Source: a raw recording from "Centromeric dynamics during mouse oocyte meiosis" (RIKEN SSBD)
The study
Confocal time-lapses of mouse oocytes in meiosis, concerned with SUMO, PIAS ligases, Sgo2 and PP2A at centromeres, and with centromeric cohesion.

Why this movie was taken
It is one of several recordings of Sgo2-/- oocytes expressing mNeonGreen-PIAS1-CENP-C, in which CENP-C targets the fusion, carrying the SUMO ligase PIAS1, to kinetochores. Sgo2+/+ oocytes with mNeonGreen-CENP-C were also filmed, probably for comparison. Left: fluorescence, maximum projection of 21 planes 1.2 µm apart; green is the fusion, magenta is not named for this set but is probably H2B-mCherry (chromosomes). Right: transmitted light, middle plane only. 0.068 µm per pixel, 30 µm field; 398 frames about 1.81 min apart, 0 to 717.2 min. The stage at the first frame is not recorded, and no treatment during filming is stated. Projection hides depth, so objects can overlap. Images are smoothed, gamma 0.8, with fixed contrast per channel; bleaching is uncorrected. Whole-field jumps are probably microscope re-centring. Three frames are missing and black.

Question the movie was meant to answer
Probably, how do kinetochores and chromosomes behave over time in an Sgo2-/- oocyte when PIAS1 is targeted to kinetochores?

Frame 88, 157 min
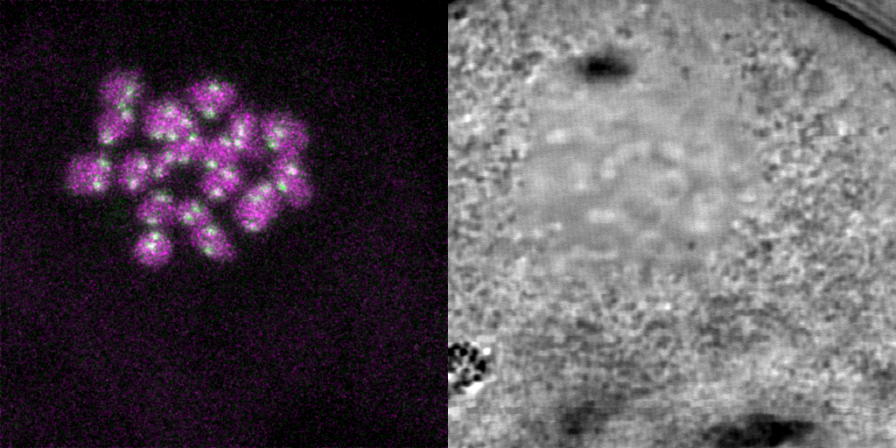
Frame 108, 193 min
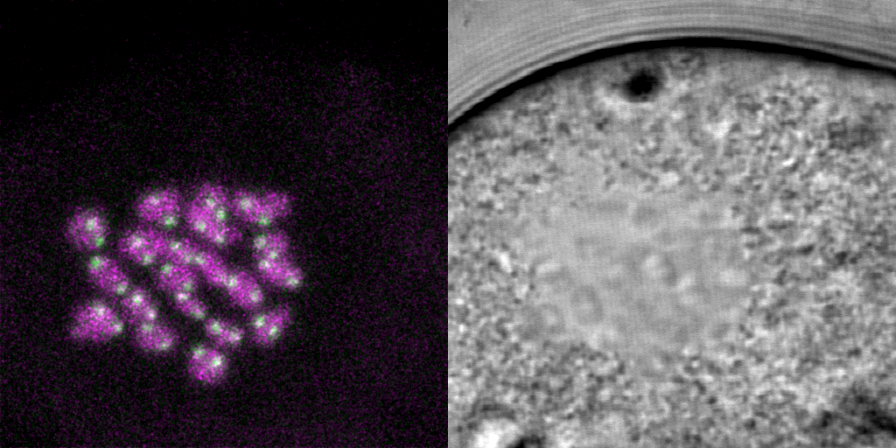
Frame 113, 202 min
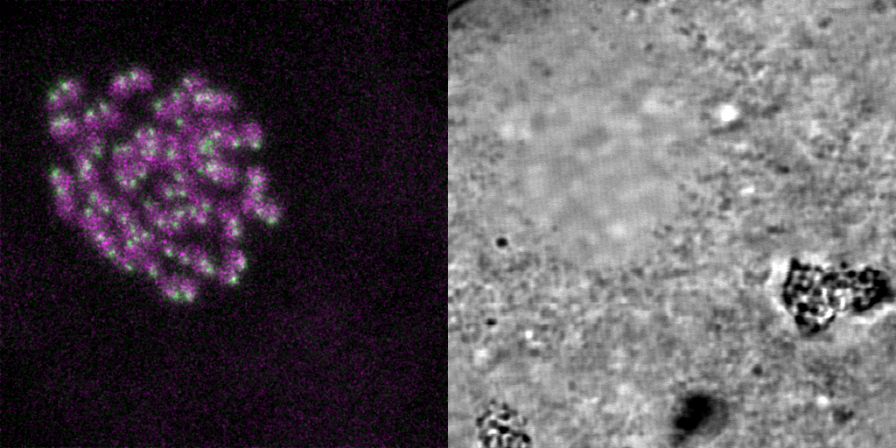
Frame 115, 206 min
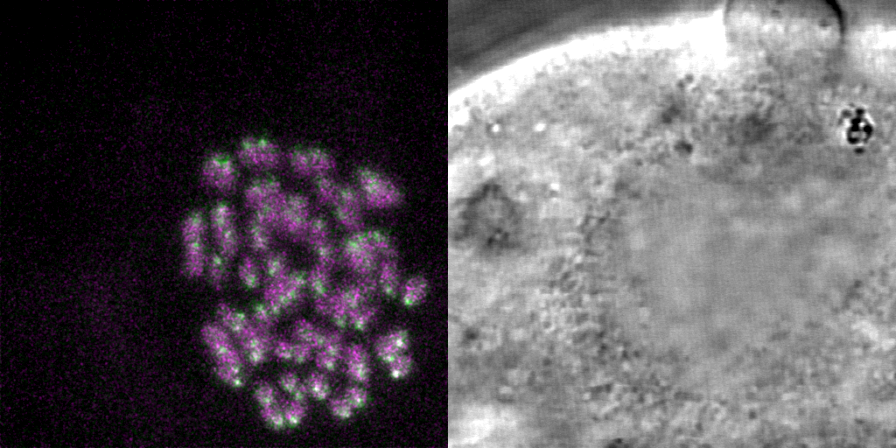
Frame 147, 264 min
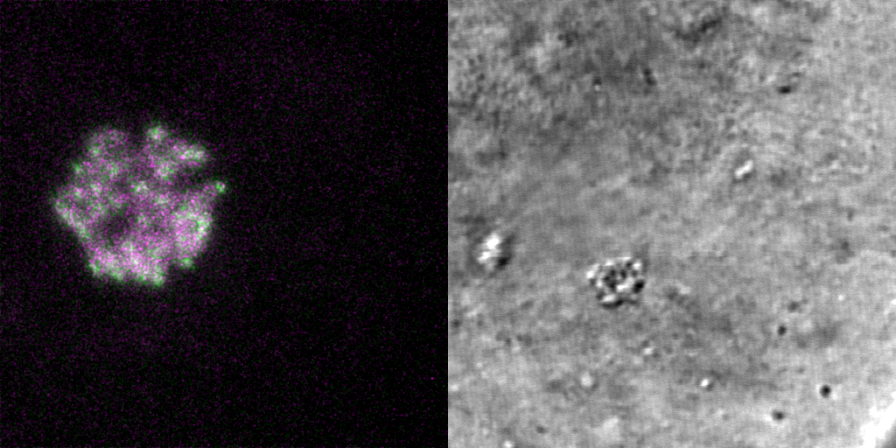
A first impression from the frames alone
The PIAS1–CENP-C fusion floods chromosome arms only between the two meiotic divisions. Frames: the fusion is confined to foci through 206 min, coats the chromatin by 224 min, still coats it at 246–266 min, and has largely left the arms by 285 min. Notes: signal on chromatin relative to histone doubled by 213 min, before crowding, and nearly halved between 273 and 293 min. Established: Cdk1 activity dips between meiosis I and II. Inference: dephosphorylation probably exposes chromatin binding by PIAS1 or CENP-C, so the SUMO ligase would sit along whole arms just when cohesion is meant to be re-set. The kinetochore-targeting design would then not be kinetochore-restricted in this window. The signal may also be a live marker of the interphase-like gap.

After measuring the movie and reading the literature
Kinetochore tag also coats chromosomes between meiotic divisions
In four of four mouse eggs, a fluorescent protein built to mark kinetochores doubled along whole chromosomes as the first meiotic division ended and fell back 67-78 minutes later; the one dividing egg filmed with CENP-C alone showed the rise too, so the attached PIAS1 enzyme does not seem to be needed for it.

Two things come first. The proposed cause, dephosphorylation as Cdk1 falls, was never manipulated or measured here. And the proposed role of PIAS1 met a counterexample.

The observation itself is solid: in four of four oocytes expressing the PIAS1-CENP-C fusion, green on chromosome arms, relative to magenta on the same pixels, rises 2.0- to 2.35-fold as anaphase I begins and later returns. Half-rise to half-fall takes 67-78 min. In the main movie the ratio goes 0.40, 0.82, 0.42. The rise begins at frames 113-114, not 118, when chromosomes are most spread, so crowding does not start it. It persists 0.7-0.9 um from any focus and with a second estimator. Bleed-through is about 0.015. Simulated maximum projections with a constant true ratio change by about 12% on compaction, far short of doubling; per-plane data were not available.

One statement is wrong: the fusion is not confined to foci beforehand. Arms already carry a weaker steady coat.

CENP-C alone, in an Sgo2+/+ oocyte, also rises at anaphase I: 0.12 to 0.41, with total green nearly doubling while total magenta changes little. This is one of one dividing oocyte; the other never divides. So neither PIAS1 nor loss of Sgo2 appears necessary for the rise. Limits: its film ends before any fall; early in its rise magenta thins more than green gains; later compaction overlaps; and genotype, probe and expression differ between sets. PIAS1 may add extent or duration.

The best explanation is that CENP-C's chromatin affinity, or chromatin accessibility in general, is released at M-phase exit and suppressed again later. No inert tagged chromatin protein was filmed, so these cannot be separated. Repo-Man, which jumps to bulk chromatin at anaphase onset and on Cdk inactivation (PMC3480639), is the nearest opened precedent; Cdk1 activity is reported undetectable at meiosis I exit. What remains new is the protein, the oocyte setting and the reversal within one gap between divisions.

For users of such tools, a CENP-C-tethered enzyme in these four oocytes was not restricted to kinetochores in this window. Whether it acted on arms, and whether endogenous CENP-C behaves so, are unknown. The probable source paper (Ding et al. 2018) could not be read, so its treatment of this is unchecked. Decisive tests: an inert tagged chromatin binder, low-level CENP-C filmed into meiosis II, PIAS1 alone, and Cdk1 or phosphatase inhibition.

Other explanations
1. PIAS1's own DNA or SUMO binding is required: against it, CENP-C alone rises in 1 of 1. PIAS1 may still add to extent or duration, untested. About 20% as main driver in the fusion movies.
2. Compaction, overlap or depth in the projection: half-rise falls at or within 2 frames of maximal area in 4 of 4; simulation gives about 12%, measured gain 100-135%. About 3% as main cause; it contributes a little to the plateau.
3. Bleed-through or clipping: rejected. Bleaching: gives the slow downward slope, not a rise.
4. Intensity dependence: in CENP-C L7 both channels dip about 40% (frames 30-39) while the ratio goes 0.19 -> 0.15 and does not recover. That is probably bleaching, so this is only a weak control; it shows no false rise.
5. General increase in chromatin accessibility, tag effects or any chromatin binder: not excluded, no inert control. About 25%, overlapping with the best explanation.
6. Loss of magenta instead of gain of green: absolute arm green rises 1.5-, 1.8-, 2.2- and 3.8-fold in the four fusion oocytes, though in L6 magenta also falls 99 -> 64, so part of L6's ratio is that.
7. Loss of Sgo2: not needed in 1 of 1 Sgo2+/+ oocyte.
8. Overexpression filling centromere sites: likely explains an arm pool, not its timing; untested.

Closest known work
Nearest: PMC3480639 (opened). Repo-Man disperses in early mitosis and moves abruptly to bulk chromatin at anaphase onset; Cdk inactivation triggers relocalisation. Same: diffuse chromatin loading at anaphase onset. Left as new: CENP-C or a CENP-C fusion, in oocyte meiosis, with a fall again before or as meiosis II begins.
PMC12436617 (opened): meiosis I-II gap, no nucleus reformed, Cdk1 activity undetectable at exit; cites Ding 2018. Differs: nothing on CENP-C or PIAS localisation in the passages read.
PMC10721191 (opened): Drosophila CENP-C joins bulk oocyte chromatin when ectopic CID recruits it. Differs: prophase to metaphase I, not an anaphase switch.
PMC9194678 (opened): PML and SUMO around chromosomes in maturing mouse oocytes. Differs: no anaphase I timing, no PIAS1 or CENP-C.
PMC7529458 (not opened; abstract): ordered dephosphorylation at mitotic exit.

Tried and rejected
Fixed-threshold focus mask, replaced by local-maximum exclusion. Arm/focus ratio: noisy because peak detection changes when foci crowd, so not used. Cytoplasmic depletion: background green falls at anaphase, but magenta falls too, so not claimed. Dwell from the late baseline: wrong for L6, replaced by the pre-anaphase baseline. Late L6 ratios mix egg and polar-body chromatin and are used only for bleed-through. The claim that PIAS1 drives the loading: not supported. The claim that the fusion is confined to foci before 206 min: wrong. Literature searches for CENP-C on arms and SUMO/PIAS in oocytes found no direct report.

